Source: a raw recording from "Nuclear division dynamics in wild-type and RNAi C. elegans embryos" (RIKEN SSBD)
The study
A collection of 3D time-lapse DIC recordings of early C. elegans embryos, either wild type (N2) or with one gene silenced by RNAi, made to measure nuclear division dynamics. Nobody chose this recording for what it shows, so it may be uneventful.

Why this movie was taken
It is one recording of many, of a single embryo after RNAi of gop-2 (C34E10.2). The collection also holds other gop-2 RNAi embryos and wild-type embryos for comparison. Imaging is label-free DIC: there is no fluorescent marker, and grey levels reflect optical relief, not the amount of any molecule. The six panels are six focal planes of the same embryo, 3.5 µm apart, in reading order, so a nucleus can pass from one panel to the next. Scale 0.158 µm per pixel; no scale bar. 168 frames, 40 s apart, 0 to 111.3 min; time zero is the start of recording, and time since fertilisation is not recorded. Anterior is not marked. Each frame was shrunk and divided by its median brightness, so overall brightness changes cannot be read. 132 frames are missing and black, leaving about 36 usable; many events may fall in gaps.

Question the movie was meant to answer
When and where do nuclei divide in an early embryo with gop-2 silenced, and does this differ from wild type?

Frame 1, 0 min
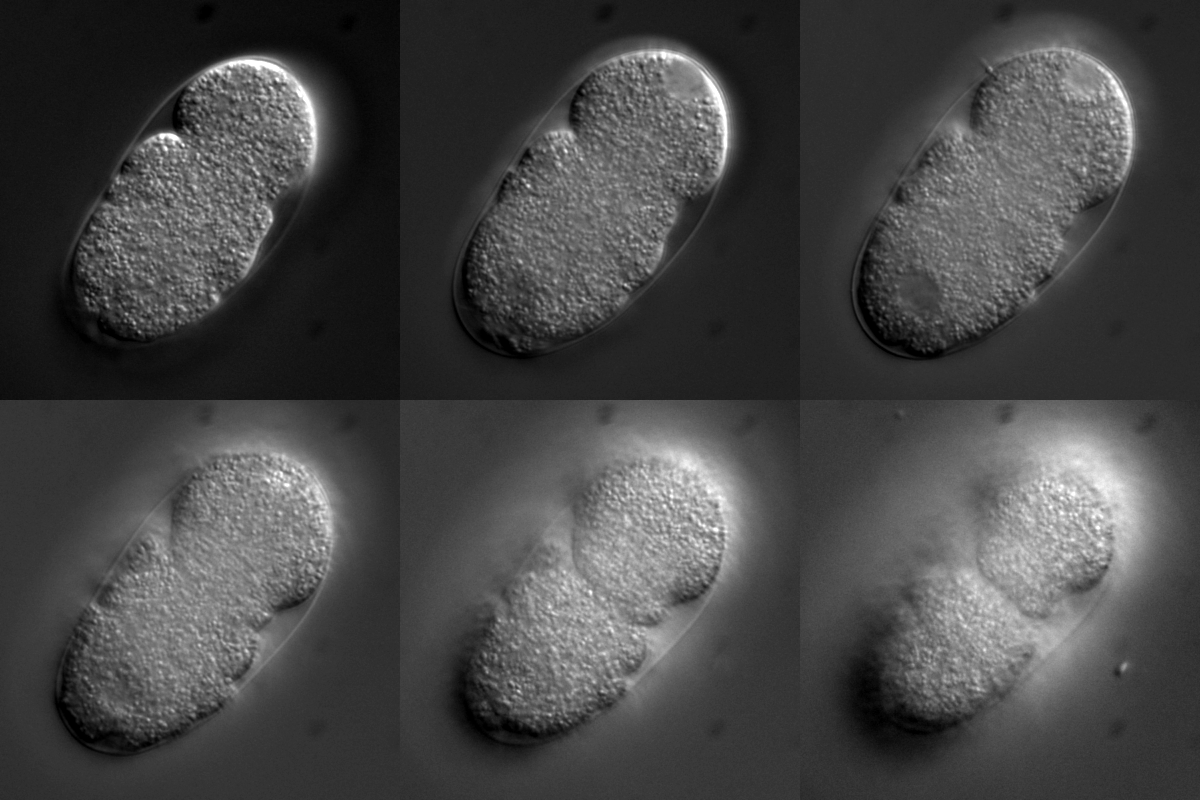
This is an early *C. elegans* embryo inside its eggshell, packed with yolk granules. DIC shows granules as relief and nuclei as smooth, granule-free discs. Normally, the sperm's centrosomes break the zygote's symmetry. Actomyosin then flows anteriorly, PAR proteins sort into opposing cortical domains, the pronuclei meet, and an asymmetric spindle divides the zygote into a larger anterior AB and a smaller posterior P1, which divides slightly later. RNAi of gop-2, named for its place in the gro-1 operon, tests whether the timing and position of these divisions depend on that gene.

The embryo is probably still one cell, at pseudocleavage. A smooth nucleus lies near each end, one close against the cortex, as expected for sperm and oocyte pronuclei before migration. The cortex pinches deeply between them, yet granular cytoplasm runs continuously through the middle planes. The apparent separation in the last planes fits a furrow encircling the cell, seen near its surface. The larger lobe is ruffled and the smaller one smooth, so the larger is probably anterior, where contractile cortex gathers. Late first cytokinesis could also produce a deep furrow between two nuclei, but nuclei so near the poles argue against it. Relaxation of the furrow and pronuclear meeting would settle it. Nothing yet shows a gop-2 effect.

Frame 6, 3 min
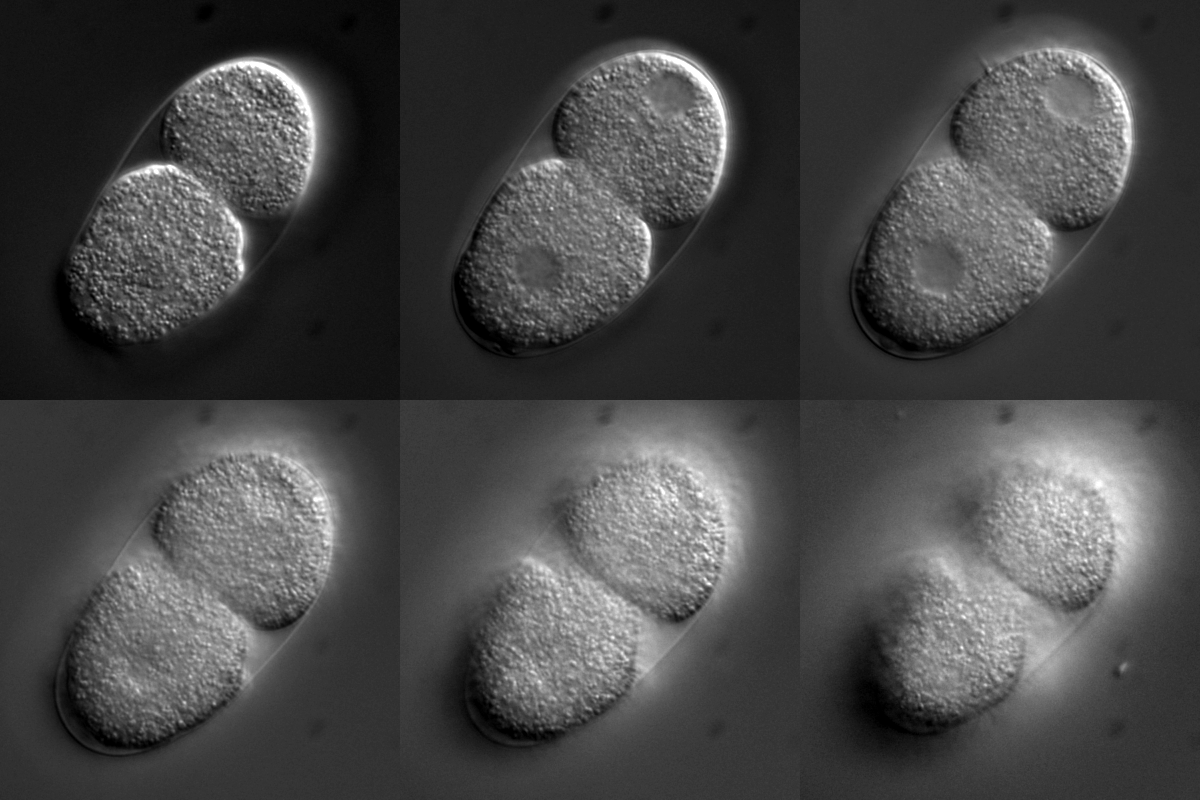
The zygote is at its deepest pseudocleavage: its contractile cortex has tightened the constriction between the two pronuclei, and cortical ruffling is fading. By 3 min the notch cuts further in from both sides, and in the last planes the lobes look almost separate. In the middle planes the line between them is faint and the granular cytoplasm still meets across it, so the cell has probably not divided. A finished first cleavage could look similar in a single plane, but no spindle, asters or chromosome separation preceded this furrow. Actomyosin gathered toward the anterior by cortical flow normally drives it, without a mitotic spindle to position it.

Both pronuclei have grown into clearer smooth discs, consistent with import through their envelopes as chromatin decondenses. Each has left the cortex and moved inward, the one in the larger lobe by the greater distance. In other wild-type zygotes, the oocyte pronucleus makes the long journey, pulled by dynein along microtubules of the sperm asters, so the larger lobe is probably anterior.

Ruffles remain only along one flank of the larger lobe, as expected when contractile cortex withdraws toward the anterior. Polarity therefore appears to be forming, with no gop-2 effect visible.

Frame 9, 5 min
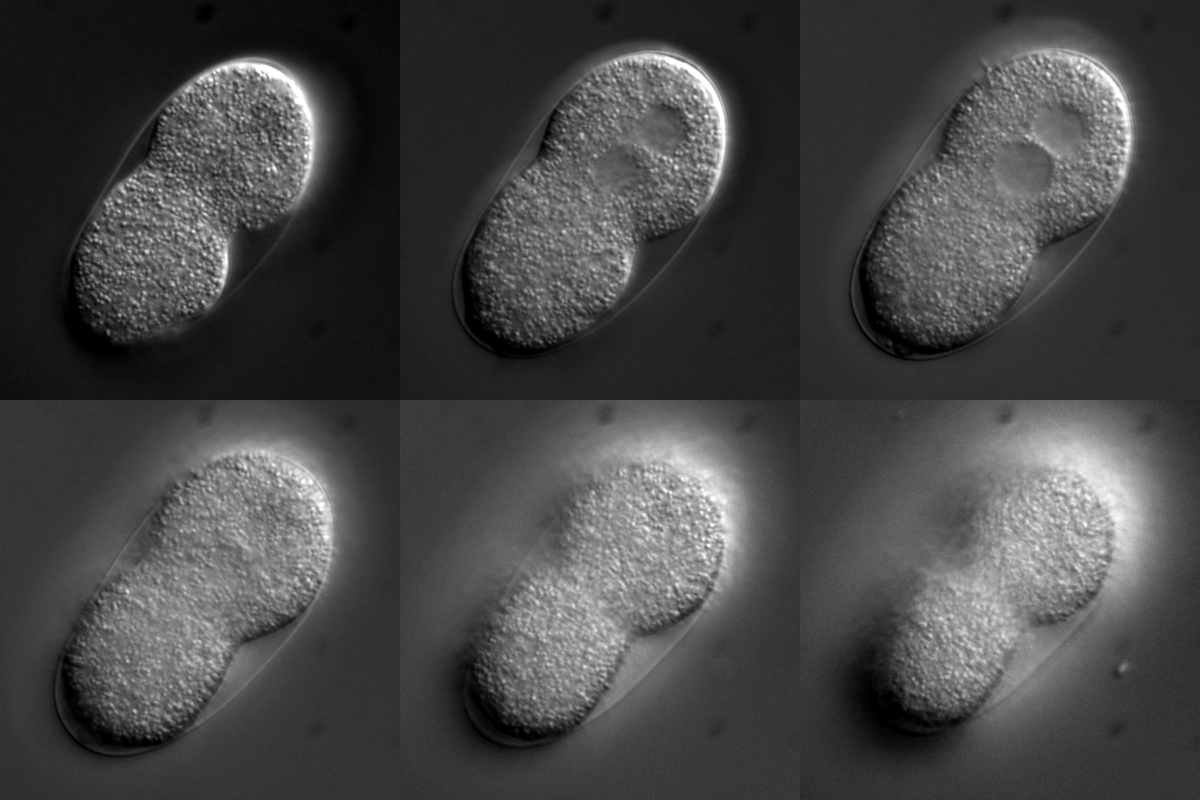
The oocyte pronucleus has migrated to the sperm pronucleus, so the embryo is still a one-cell zygote passing out of pseudocleavage. The smooth nucleus of the larger lobe has crossed the constriction, which a finished division would forbid, and now lies against or almost touching its partner in the smaller lobe. The furrow is relaxing, its notch shallower on one side and granular cytoplasm continuous through the middle planes, while the larger lobe's ruffled cortex has smoothed.

The long-travelling pronucleus is the maternal one, making the larger lobe anterior and the smaller posterior. Its partner moved only slightly inward. In other wild-type zygotes, dynein on the maternal envelope pulls it along sperm-aster microtubules, probably the mechanism here too. Posterior meeting and furrow relaxation look normal, so this stage shows no obvious gop-2 defect.

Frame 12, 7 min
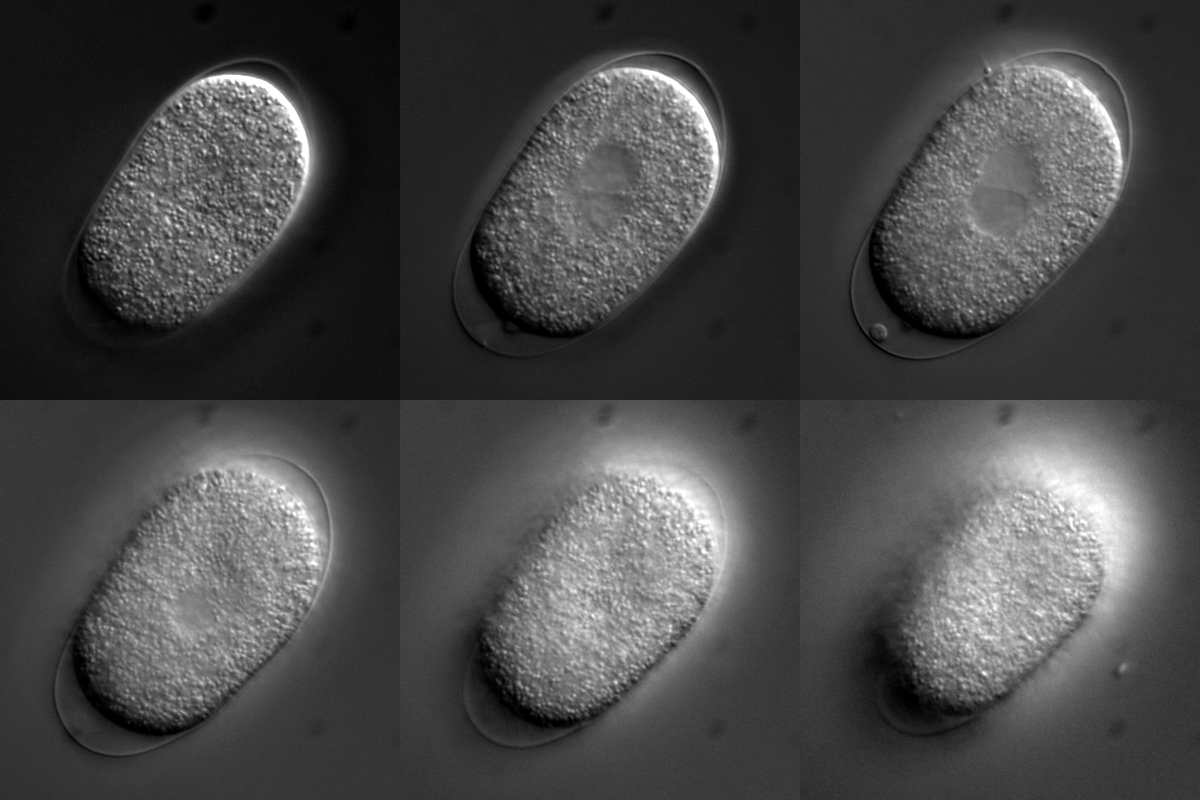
The zygote has pressed its two pronuclei together and carried them toward its centre, preparing to assemble the first spindle. They now share a flattened interface, and the pair has moved anteriorly to just behind mid-length. In other wild-type zygotes, dynein pulling on astral microtubules drives this centration and turns the centrosome pair onto the long axis. A smooth patch beside the interface may be one centrosome's aster, whose microtubules exclude yolk. The interface, where centrosomes normally sit at either end, lies oblique to the long axis, so rotation is probably partial.

The pseudocleavage furrow has vanished, leaving a smooth oval cell withdrawn from both ends of the eggshell, as expected when cortical contractility relaxes. A small round body in the anterior gap is probably a polar body, supporting my axis assignment. Both envelopes still look intact, so mitosis has not visibly begun, and I see no clear gop-2 defect.

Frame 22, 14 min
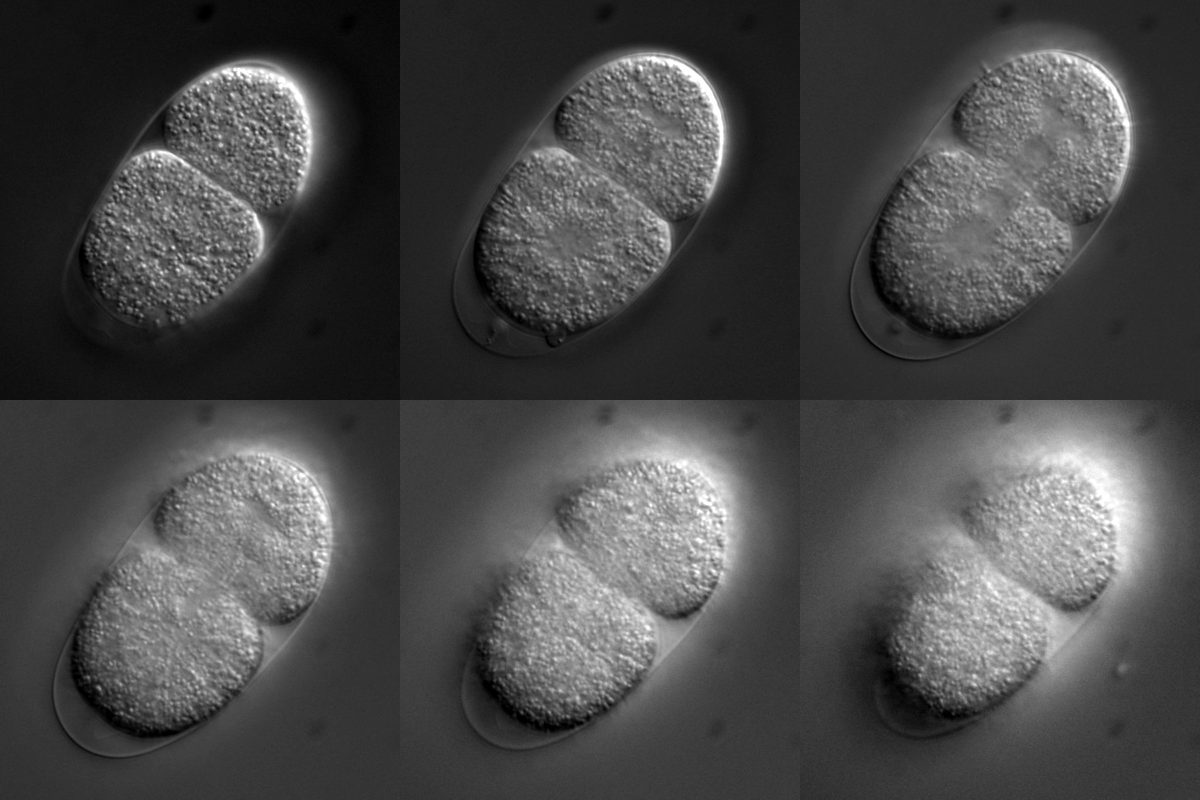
The zygote has divided its chromosomes and is completing its first true cytokinesis. At 9 min the pronuclear interface and outlines were already blurring, consistent with nuclear envelope breakdown and spindle assembly. Metaphase, anaphase and early furrowing fell in the unrecorded gap that followed. Now a deep cleft separates AB, the larger cell on the polar-body side, from the smaller P1, although the boundary stays faint in the middle planes, where spindle midzone remnants may persist and final closure cannot be judged.

AB's centrosomal aster forms a broad, roughly round clearing with yolk aligned radially around it, while P1's is a narrower strip lying across the long axis. In wild type, stronger cortical dynein pulling displaces the spindle posteriorly and flattens the posterior centrosome, probably explaining this asymmetry too. Small smooth patches between each aster and the cleft are probably reforming nuclei.

Unequal division and going from blurring pronuclei to cleavage within about five minutes look normal, so gop-2 RNAi has not visibly impaired polarity or this mitosis.

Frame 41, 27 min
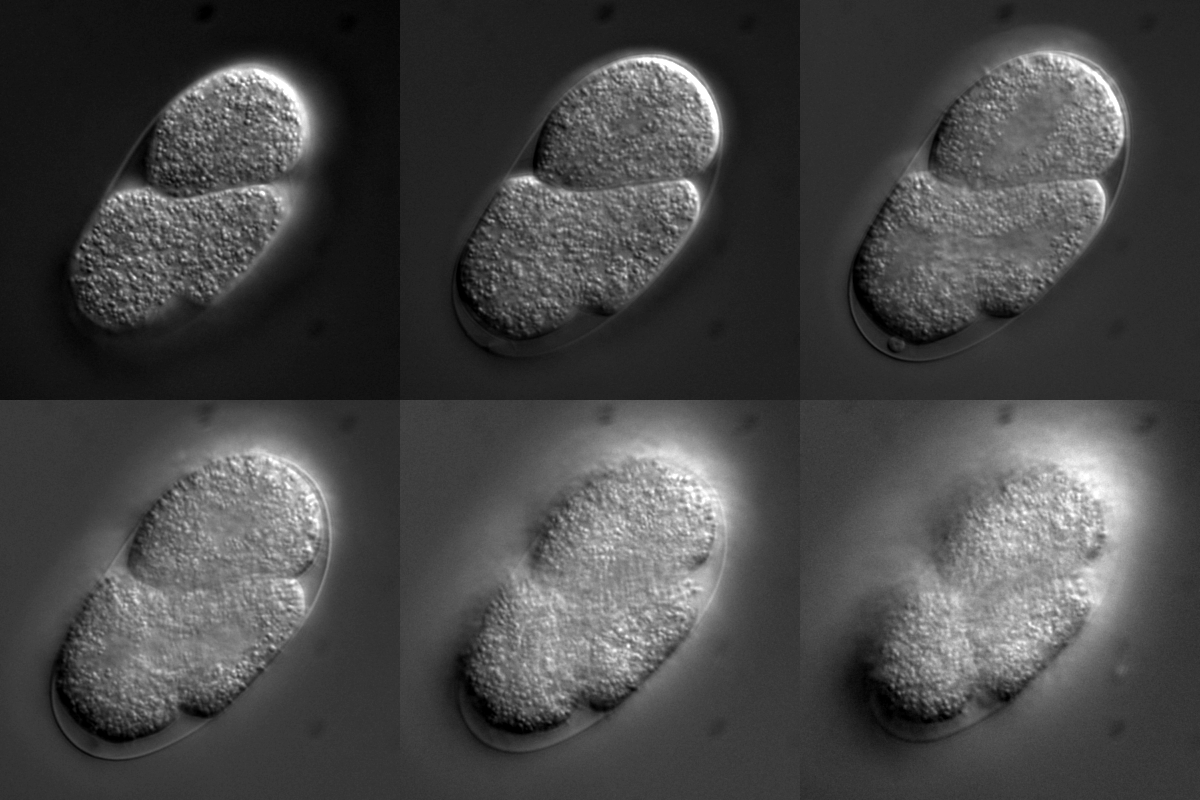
AB has entered anaphase and begun cytokinesis ahead of P1, preserving their normal order. By 20 min both cells had rebuilt round interphase nuclei. At 25 min P1's nucleus was still large and distinct and had moved toward the cell's centre, while AB's was smaller and blurred amid radially aligned yolk, consistent with nuclear envelope breakdown. Now AB is stretched across the embryo, with fibrous streaks between its ends and a notch cutting in from its outer surface, deeper in the lower planes. P1 has lost its sharp nuclear outline, leaving an elongated clearing that is probably an early spindle near the long axis.

The eggshell leaves AB little room, so its elongation has skewed: one end slid posteriorly and the AB–P1 boundary tilted. The posterior daughter will probably become ABp, marking the future dorsal side. In wild type, faster AB mitotic entry reflects unequal cell-cycle regulators and checkpoint activity. Here, division order and orientation show no obvious gop-2 defect.

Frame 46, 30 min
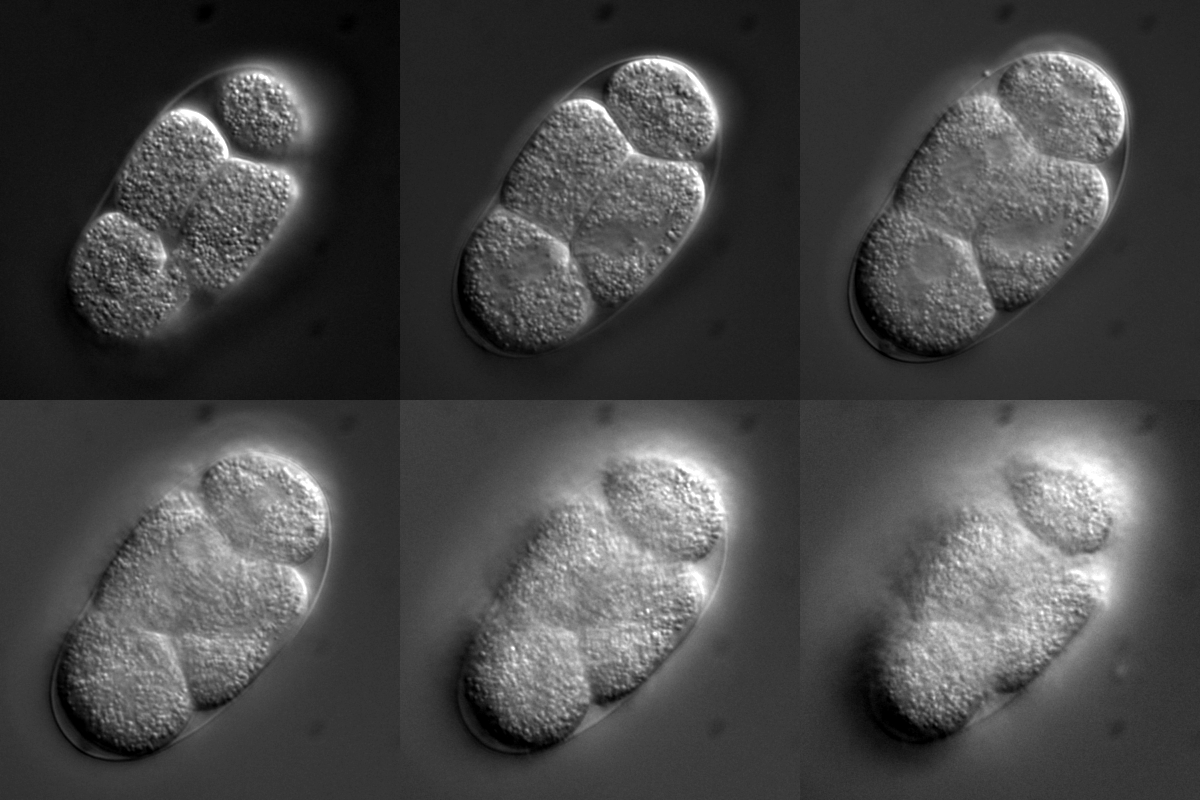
P1 has divided and AB has finished or nearly finished cleaving, taking the embryo to four cells in about three minutes. AB's furrow has cut through to separate ABa, at the anterior end, from ABp. P1's division along the long axis has set a smaller, rounded P2 at the posterior pole and a larger EMS opposite ABp. A smooth, roughly round disc in ABa is probably its reforming nucleus, while ABp and EMS hold less regular clearings. Final abscission cannot be judged in the blurred lower planes.

Skewing of AB inside the shell has produced the usual rhombus, supporting ABp as dorsal and placing EMS ventrally. P2 abuts both neighbours; in wild type, it sends ABp a Delta–Notch signal and EMS a Wnt signal, neither visible here.

P1's short lag behind AB, its unequal cleavage and this arrangement all look normal, so I still see no obvious gop-2 defect.

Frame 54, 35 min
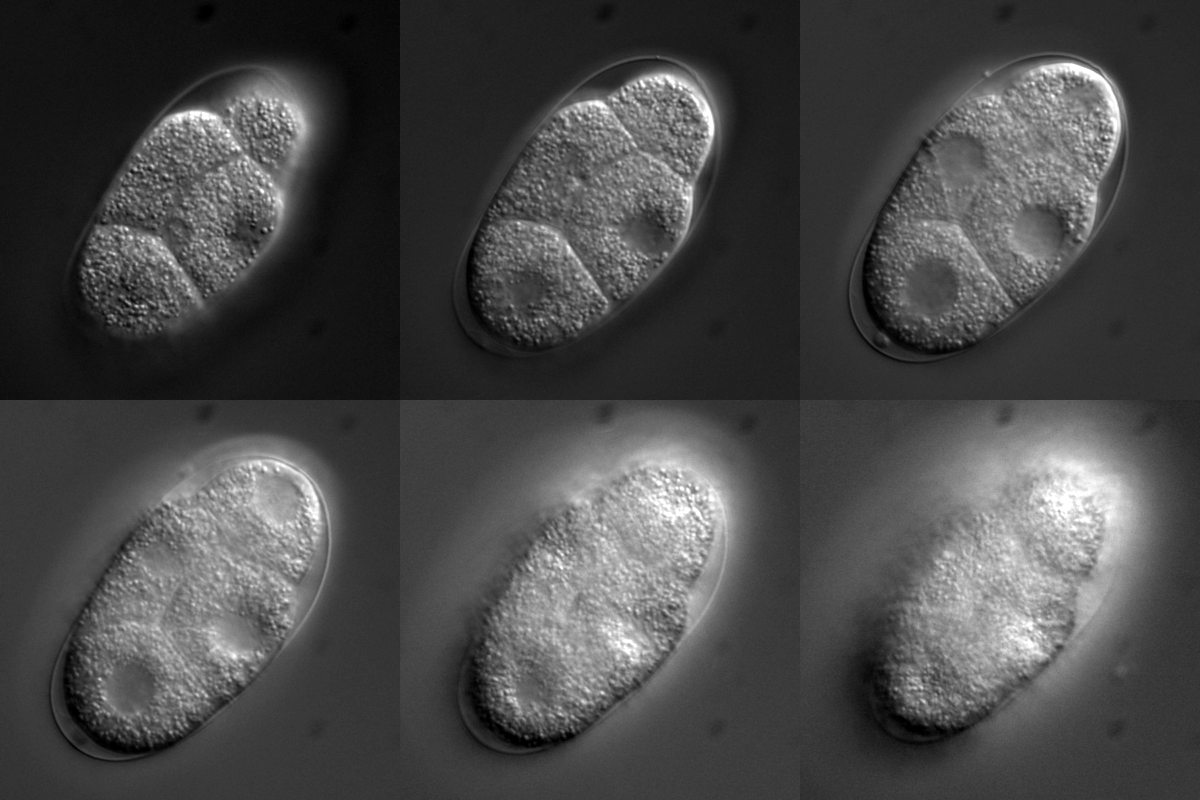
All four cells have returned to interphase, rebuilding nuclei while pressing their surfaces together. ABa and ABp now hold large, round, granule-free nuclei, each spanning several planes, where 30 min showed only smaller or irregular clearings. EMS has a smaller, fainter nucleus, and P2's lies close to the posterior pole. Nuclear import after envelope closure probably drives this growth. The AB sisters' matching size fits their shared birth and earlier start, and supports the ABp and EMS assignments. In wild type, early cells go straight into S phase without gap phases, so DNA replication is probably under way.

The rounded mitotic cells have relaxed into flattened contacts: ABa has a straighter boundary with its neighbours, P2 sits closer against the others, and the deep clefts are mostly gone. Falling cortical tension after mitosis, together with cadherin adhesion, probably explains this compaction. A small round body, probably a polar body, in the gap beside ABa supports the anterior assignment. No gop-2 defect is evident.

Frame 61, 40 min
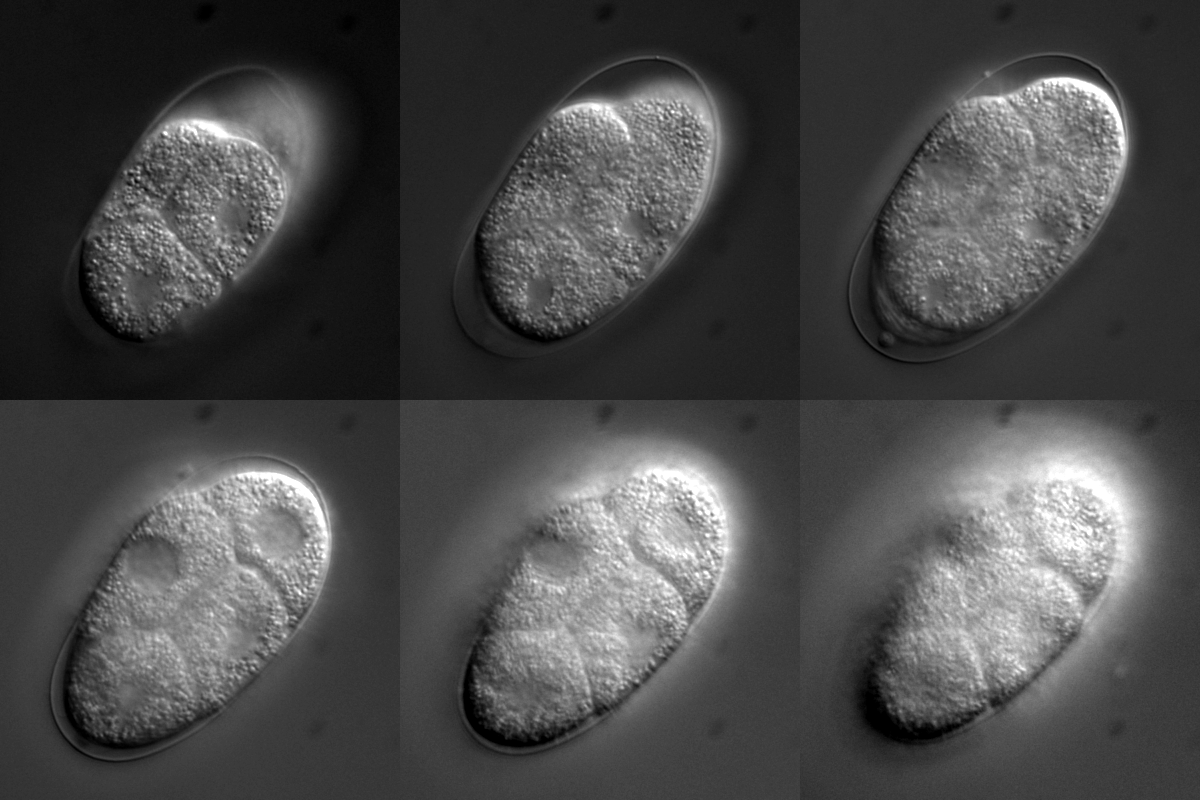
ABa and ABp have entered mitosis together, while EMS and P2 remain in interphase. At 37 min both AB nuclei were still large and round. Now each has given way to small, ill-defined clearings, consistent with nuclear envelope breakdown and spindle assembly. These clearings span several focal planes, so the spindles probably lie largely along the viewing axis, the expected left-right direction in this side view. Separated chromosomes and furrows are not clear, so anaphase cannot be claimed. EMS and P2 keep distinct nuclei.

The cells have also shifted within a stationary eggshell: P2 has left the uppermost plane, the EMS and P2 nuclei appear deeper, and ABa has withdrawn from the anterior shell in upper planes. AB rounding or elongation in the confined shell probably drives this tilt.

Paired AB entry, about 13 min after AB's anaphase and ahead of EMS and P2, preserves wild-type order and shows no obvious gop-2 delay.

